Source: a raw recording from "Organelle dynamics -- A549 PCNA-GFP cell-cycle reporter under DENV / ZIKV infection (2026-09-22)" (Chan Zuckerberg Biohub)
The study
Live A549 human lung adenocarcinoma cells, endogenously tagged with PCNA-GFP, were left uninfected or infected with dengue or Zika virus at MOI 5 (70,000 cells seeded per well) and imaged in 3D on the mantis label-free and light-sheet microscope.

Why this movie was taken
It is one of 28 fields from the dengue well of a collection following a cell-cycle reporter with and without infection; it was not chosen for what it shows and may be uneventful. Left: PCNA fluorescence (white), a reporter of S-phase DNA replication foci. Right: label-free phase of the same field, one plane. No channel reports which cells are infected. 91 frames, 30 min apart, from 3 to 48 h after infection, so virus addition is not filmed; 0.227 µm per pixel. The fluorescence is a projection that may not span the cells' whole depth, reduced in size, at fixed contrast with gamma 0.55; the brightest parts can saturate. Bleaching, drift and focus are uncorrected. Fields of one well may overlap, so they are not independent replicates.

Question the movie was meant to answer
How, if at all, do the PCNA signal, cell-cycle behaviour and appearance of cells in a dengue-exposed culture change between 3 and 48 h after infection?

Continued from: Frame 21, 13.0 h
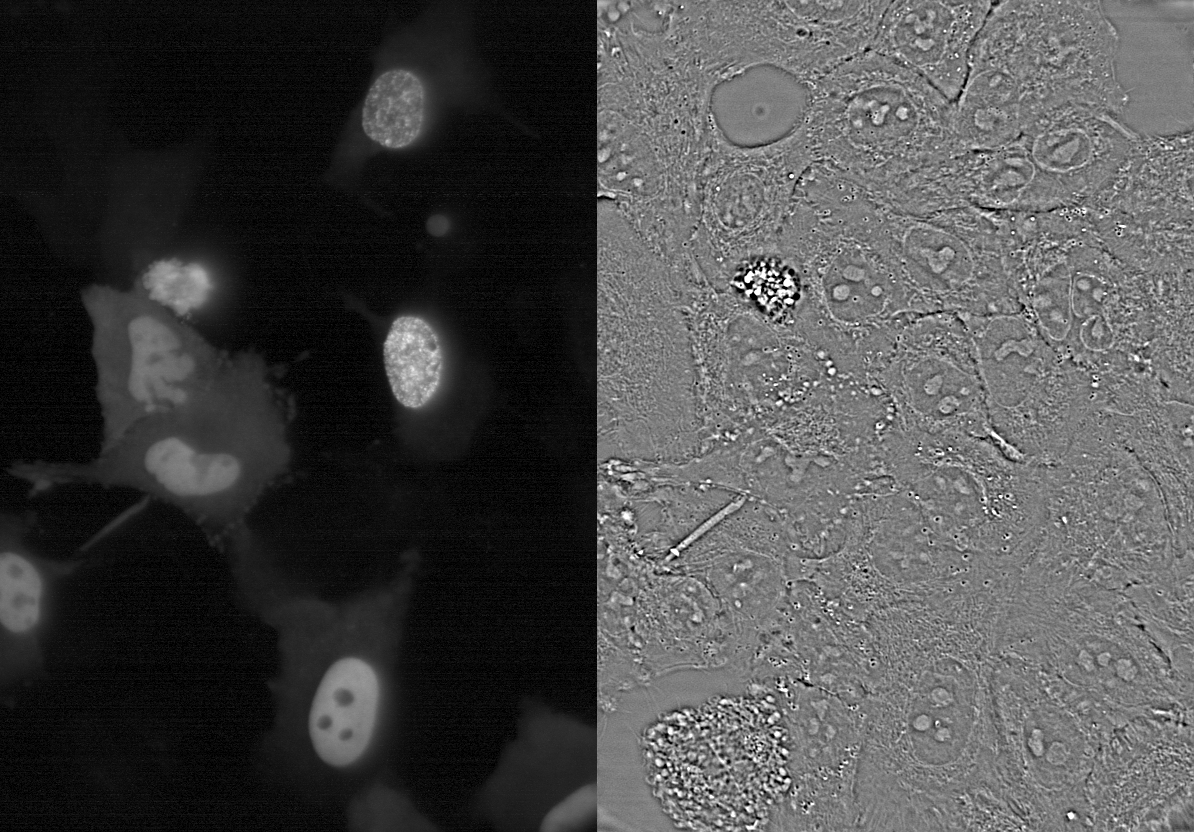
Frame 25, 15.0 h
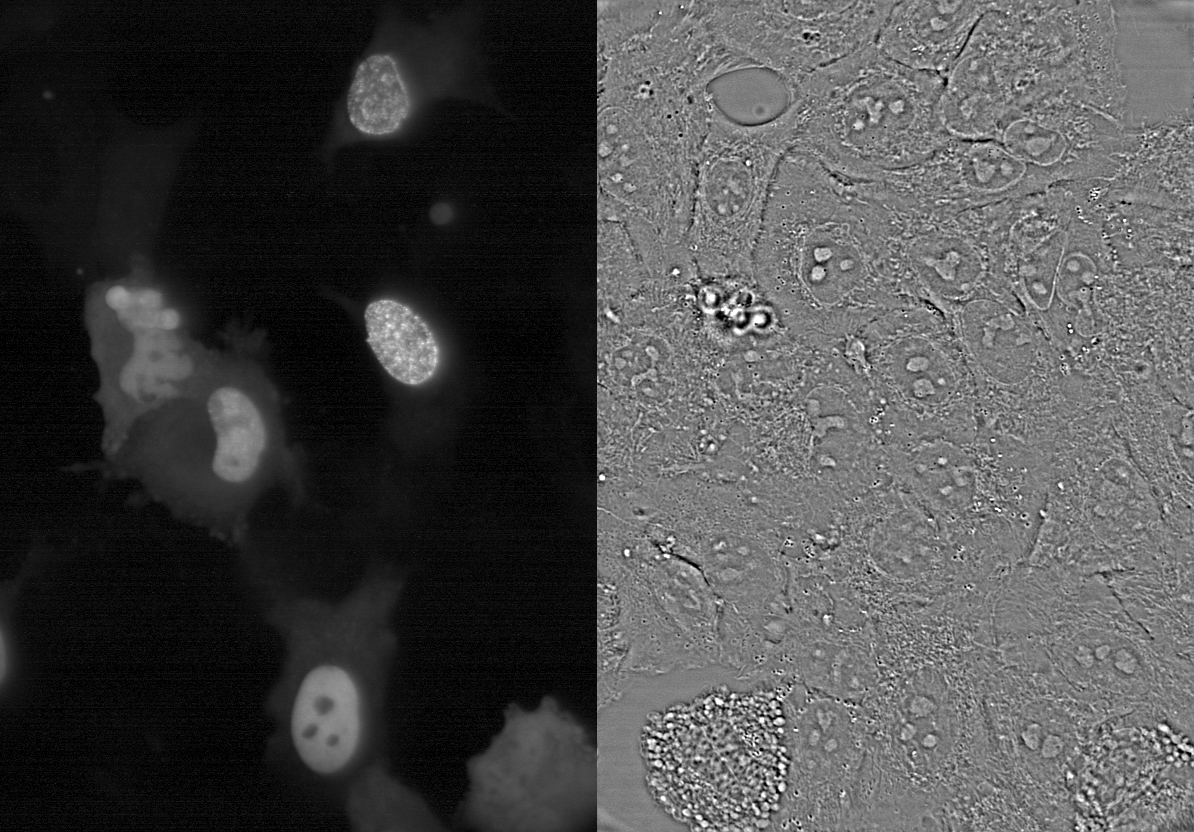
The dead cell breaks into larger, smooth bodies, strengthening the apoptotic reading. Its granular remains persist at 13.5 h, then become a few rounded bodies strung over the lobed-nucleus neighbour by 15.0 h. They retain PCNA, so their membranes are probably still largely sealed; overlap alone does not show engulfment.

The strand between the sisters fades by 14.0 h and is gone by 14.5 h, fitting abscission, though retraction-fibre detachment is possible. The right sister's nucleus swings to the opposite side of its cell without clear foci.

At the left edge, a PCNA-negative cell rounds on retraction fibres at 13.5 h, forms two bodies by 14.0 h and flattens by 14.5 h, so division continues. The lower-right cell, which lost its foci around 8.5 h, retracts and blebs by 14.0 h as PCNA spreads throughout. Mitosis or death could explain this; nuclear re-formation would distinguish them.

The upper central nucleus gains a focus-rich rim, and the lower shows brighter clusters and rim foci, 9 h after onset: both suggest mid-S.

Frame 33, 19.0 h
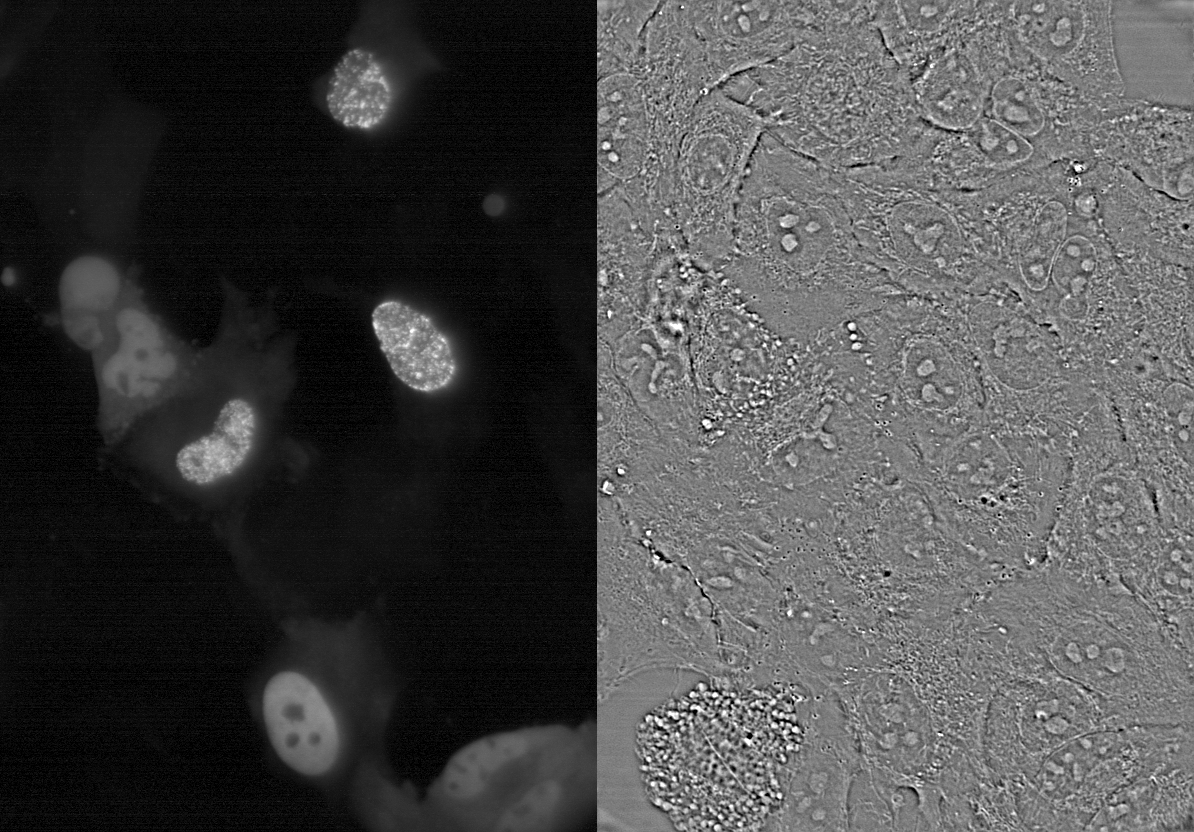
The right sister cell enters S phase about 5 h after its nucleus re-formed. Its kidney-shaped nucleus is even at 15.0 h but filled with PCNA foci by 15.5 h, which persist to 19.0 h, so clamps are probably loading at newly fired origins after a short G1.

Both central nuclei are still replicating, with foci gathering into fewer, brighter clusters, as in mid to late S. The lower has had foci for 13 h and the upper for at least 16 h. Three nuclei followed from first to last focus in uninfected fields took 13.5–15.5 h, so S phase is long in these cells anyway. The upper nucleus is only slightly beyond that range, and slowing by dengue cannot be claimed.

The lower-right cell's division is supported: PCNA returns to two separate nuclei with dark nucleoli side by side by 16.5 h, and the cells flatten by 18.5 h. That rules out the death I had considered at 14.0 h and fits two daughters, though I saw no furrow and a binucleate cell is possible.

The apoptotic bodies become one large, smooth, PCNA-retaining sphere, probably by swelling or fusion. Their lobed neighbour becomes vesicular from 17.0 h but stays intact. The smooth lower nucleus still shows no foci.

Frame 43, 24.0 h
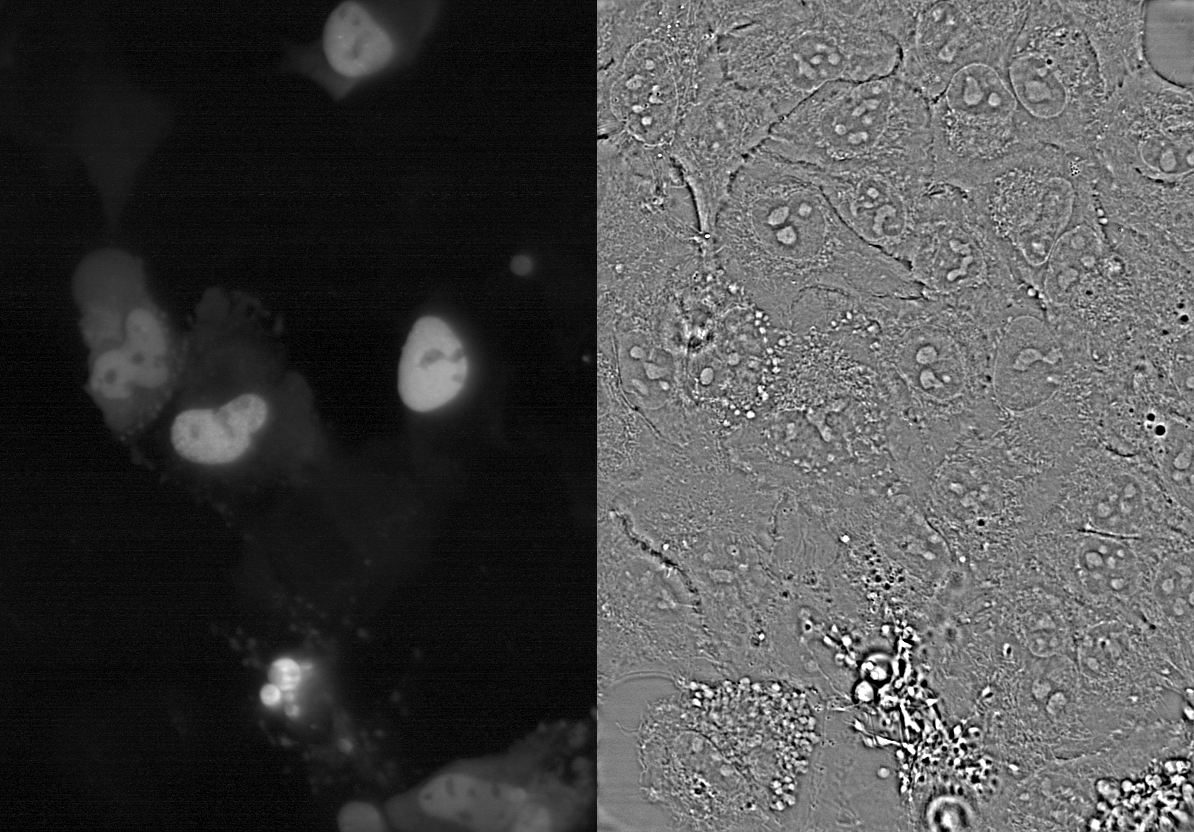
The smooth lower cell dies, probably by apoptosis, without having shown replication foci. Its nucleus and nucleoli look normal at 22.0 h; by 22.5 h the cell has collapsed and blebbed, with PCNA in a compact body that breaks into several bright spheres by 23.0 h. Compaction followed by fragmentation argues against mitosis; dengue is one possible cause.

Both long-replicating nuclei finish S phase and appear to enter G2. The upper has large late clusters at 20.5 h and only traces at 21.0 h. The central one coarsens to sparse, bright clusters by 23.5 h, then is even by 24.0 h: 18 h of replication, completed, but 2.5–4.5 h longer than in the three uninfected nuclei.

The right sister behaves differently. Its foci are strong until 19.5 h and nearly gone by 20.5 h, about 5 h after appearing, without the coarse late-S clusters that precede S-phase exit in the other nuclei. Replication has probably stopped early, from stalling or damage, unless the foci were transient repair.

PCNA-negative cells still divide: one at the right retracts by 19.5 h, is round at 20.0 h and has re-spread by 20.5 h. The long-blistered mass proves to be two apposed cells with a straight boundary between them: from 21.5 h one flattens, revealing a nucleus with nucleoli, while the other stays blistered.

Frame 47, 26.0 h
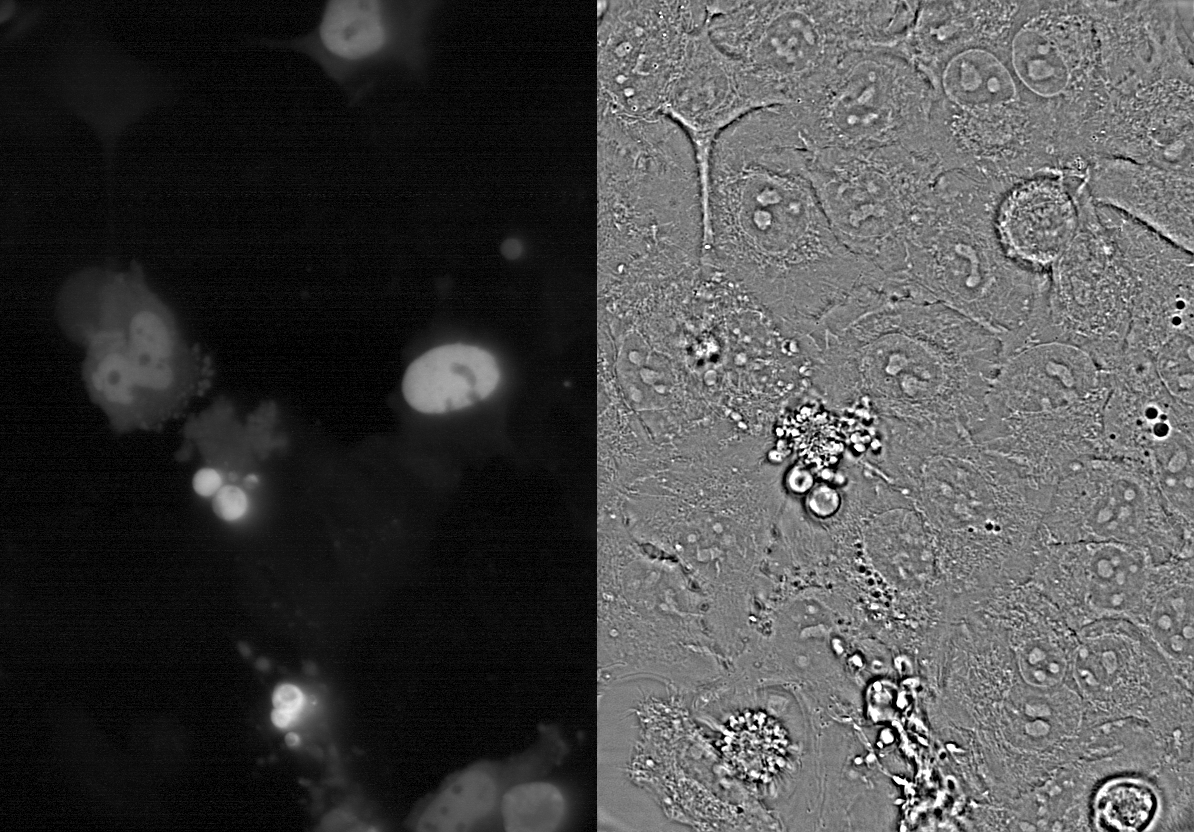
The right sister cell dies, probably by apoptosis, about 15 h after its own division. Its kidney-shaped nucleus is still finely granular and its cell spread at 24.5 h. By 25.0 h the cell has contracted into blebs around a compact, PCNA-bright nucleus, and by 26.0 h most PCNA sits in two smooth spheres beside a dim cytoplasmic remnant. Nuclear compaction, then fragmentation, argues against mitosis. This death makes stalled replication or damage more plausible for its brief foci, but dengue, light stress and a faulty division remain possible causes.

The central nucleus stays even around dark nucleoli, consistent with G2, and has not entered mitosis 2 h after losing its foci.

One of the two lower-right cells also dies. It is heavily blebbed by 24.0 h and shrinks by 26.0 h to a smooth, round, PCNA-containing body without a furrow, favouring death over mitosis, while the nucleus beside it stays intact in spread cytoplasm. That separate fate supports two daughter cells rather than one binucleate cell.

In the blistered pair, the vesicular cell suddenly condenses into a compact, granular mass at 26.0 h and is probably dying, while its flattened partner remains. A PCNA-negative cell at the upper right rounds up, probably entering mitosis, so division seems to continue alongside death.

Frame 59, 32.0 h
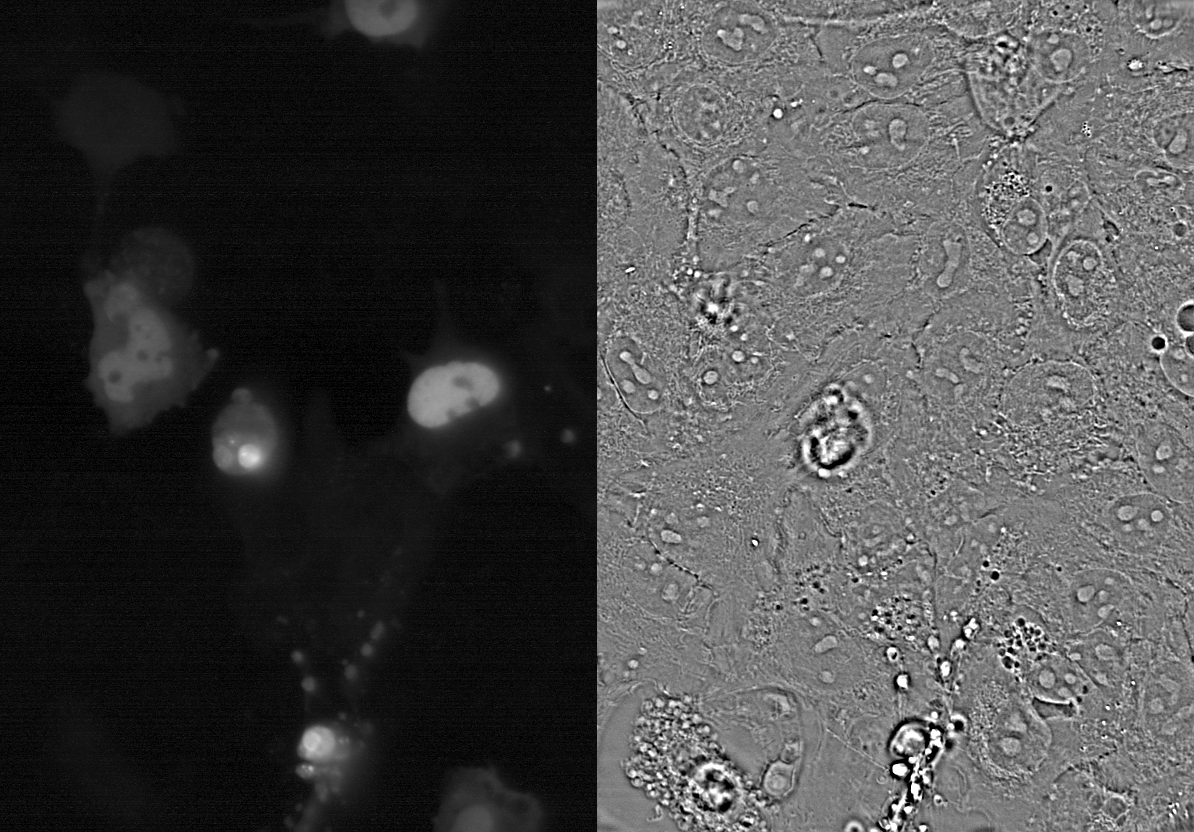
The central nucleus holds in apparent G2, now 8 h after its replication foci vanished: PCNA stays even around dark nucleoli. The nucleus above it also lacks foci, about 11 h after losing most of its own, though it is partly out of view. The large left nucleus entered mitosis within about 3 h, and three uninfected nuclei took roughly 2–6.5 h, so both probably have a checkpoint delay. Replication damage, light stress or dengue could hold them there.

Division continues elsewhere: the rounded PCNA-negative cell at the upper right forms two bodies by 27.0 h and flattens by 28.0 h. Two more cells round beside the dead sister at 27.5 h; the upper flattens by 28.0 h, and the lower is two blebbed bodies by 28.0 h, re-spreading by 29.0 h. A PCNA-negative cell near the top dies instead: its nucleus becomes granular at 29.5 h, and the cell is a shrunken, granular mass by 30.5 h.

The dead right sister's fragments and cytoplasm gather into a granular cluster by 27.0 h, then a smooth body around a bright inclusion by 28.0 h. PCNA retention suggests its membrane is not fully open.

Several PCNA-negative cells carry clusters of small dark perinuclear vesicles, possibly lipid droplets; uninfected cells have them too. Larger vacuoles ring one nucleus at 29.0 h and shrink by 31.0 h, so such swelling can reverse.

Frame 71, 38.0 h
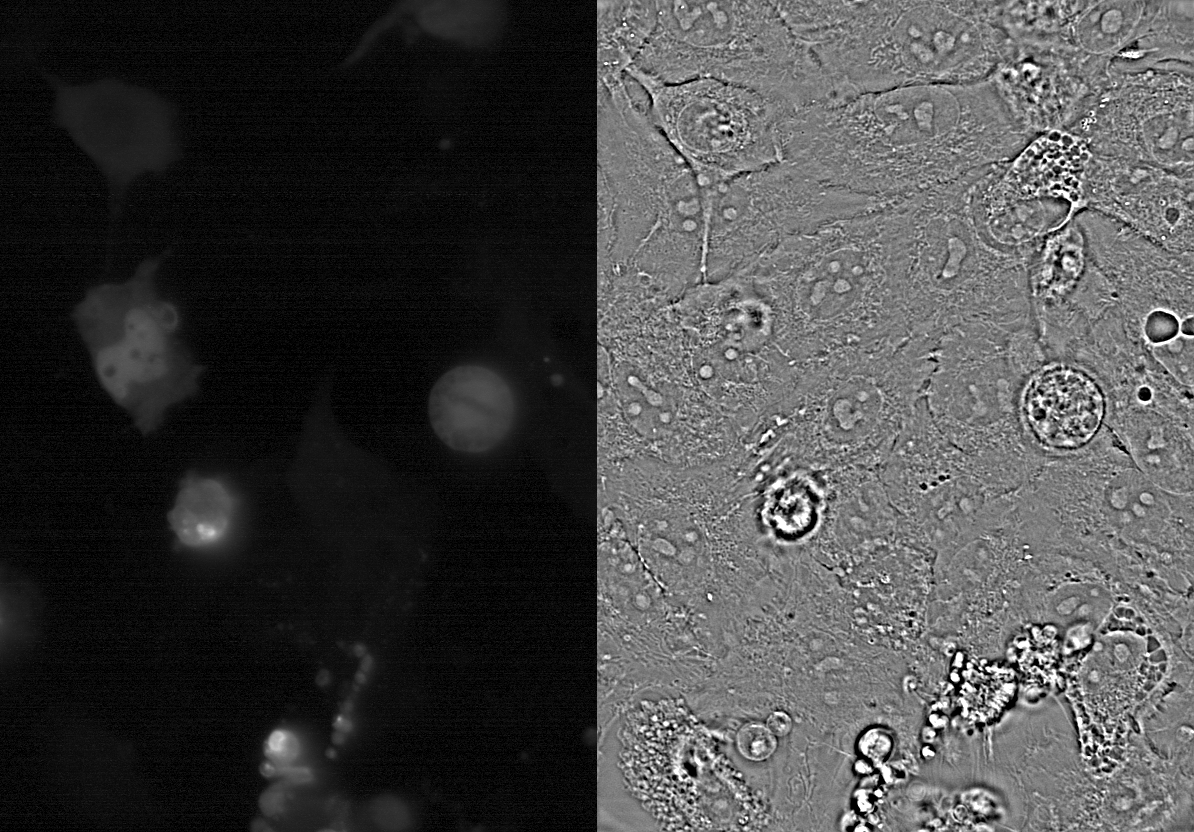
The central cell leaves its long G2 and reaches metaphase, so the delay I inferred was reversible. PCNA stays nuclear through 36.5 h, with a deep notch like that in the large left cell's prophase. By 37.0 h the envelope has broken down: PCNA fills the retracting cell and dims, consistent with dilution. From 37.5 h a single straight band across the cell excludes PCNA, probably the metaphase plate seen edge-on, and the cell is round at 38.0 h. Envelope breakdown came 13 h after its foci vanished, against about 2–6.5 h in three uninfected nuclei. Checkpoint recovery is a likely reason; segregation is still to be seen.

This cell also carries large vacuoles around its edge from 35.5 h, which exclude PCNA and persist into mitosis, so swollen compartments do not stop mitotic entry. Beneath it, a PCNA-negative cell whose nucleus is flanked by vacuoles at 36.0–37.0 h collapses into a blebbed mass at 37.5 h, and a second granular mass adjoins it by 38.0 h. Vacuoles enlarge in a surviving neighbour and in another cell near the top, where they press on the nucleus. Dengue-induced stress could do this, but infection is unmarked.

The apoptotic body on the lobed cell persists: its brighter core and thin, PCNA-containing bleb come and go between frames, so its membrane probably still swells and shrinks.

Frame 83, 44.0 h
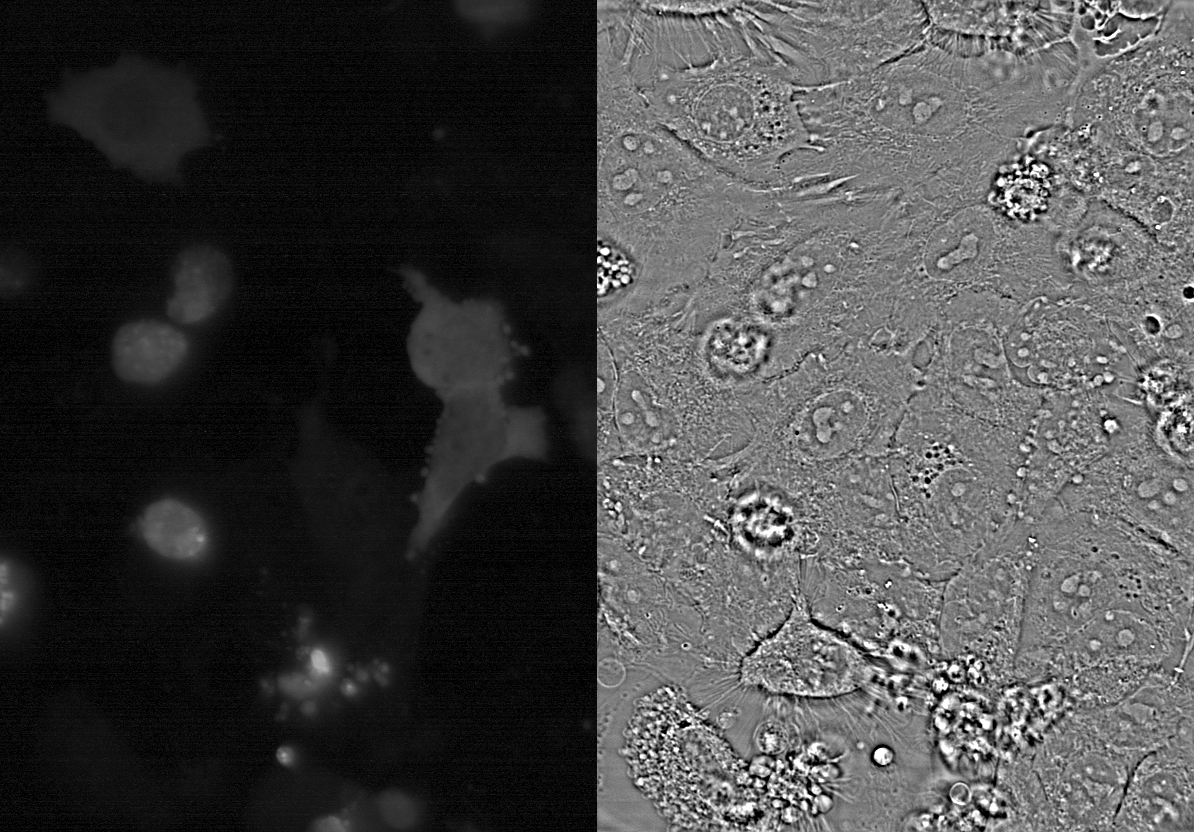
The central cell finishes the mitosis it had delayed: a furrow divides it into two lobes by 38.5 h, and the daughters bleb and re-spread side by side. Phase shows a rounded nucleus in each by about 41.0 h, and their vacuoles shrink away by 42.5 h. Yet PCNA is not concentrated in these nuclei: it is nearly even at 43.5 h. The left cell's daughters regained bright nuclei within about an hour, as did uninfected daughters. Nuclei have therefore re-formed without normal PCNA accumulation, through poor import or little retention.

The spread PCNA-rich cell with the lobed nucleus dies. Its nucleus is intact at 39.0 h; by 39.5 h it has collapsed into a blebbed body, favouring apoptosis over division. The second rounded body beside it is the older apoptotic one that already lay on it. Another blebbed, PCNA-bright dead cell shows at the left edge.

Large vacuoles have two outcomes. The upper vacuolated PCNA-negative cell collapses at 43.0 h. The lower one loses its vacuoles between 41.0 and 42.5 h and stays flat with a normal nucleus and nucleoli, so vacuolation here is not necessarily lethal.

PCNA-negative cells still divide: one at the lower right is two-lobed at 39.0 h and re-spread by 39.5 h. Another is retracted at 40.0 h and flat by 40.5 h, and others stand on retraction fibres at 44.0 h.

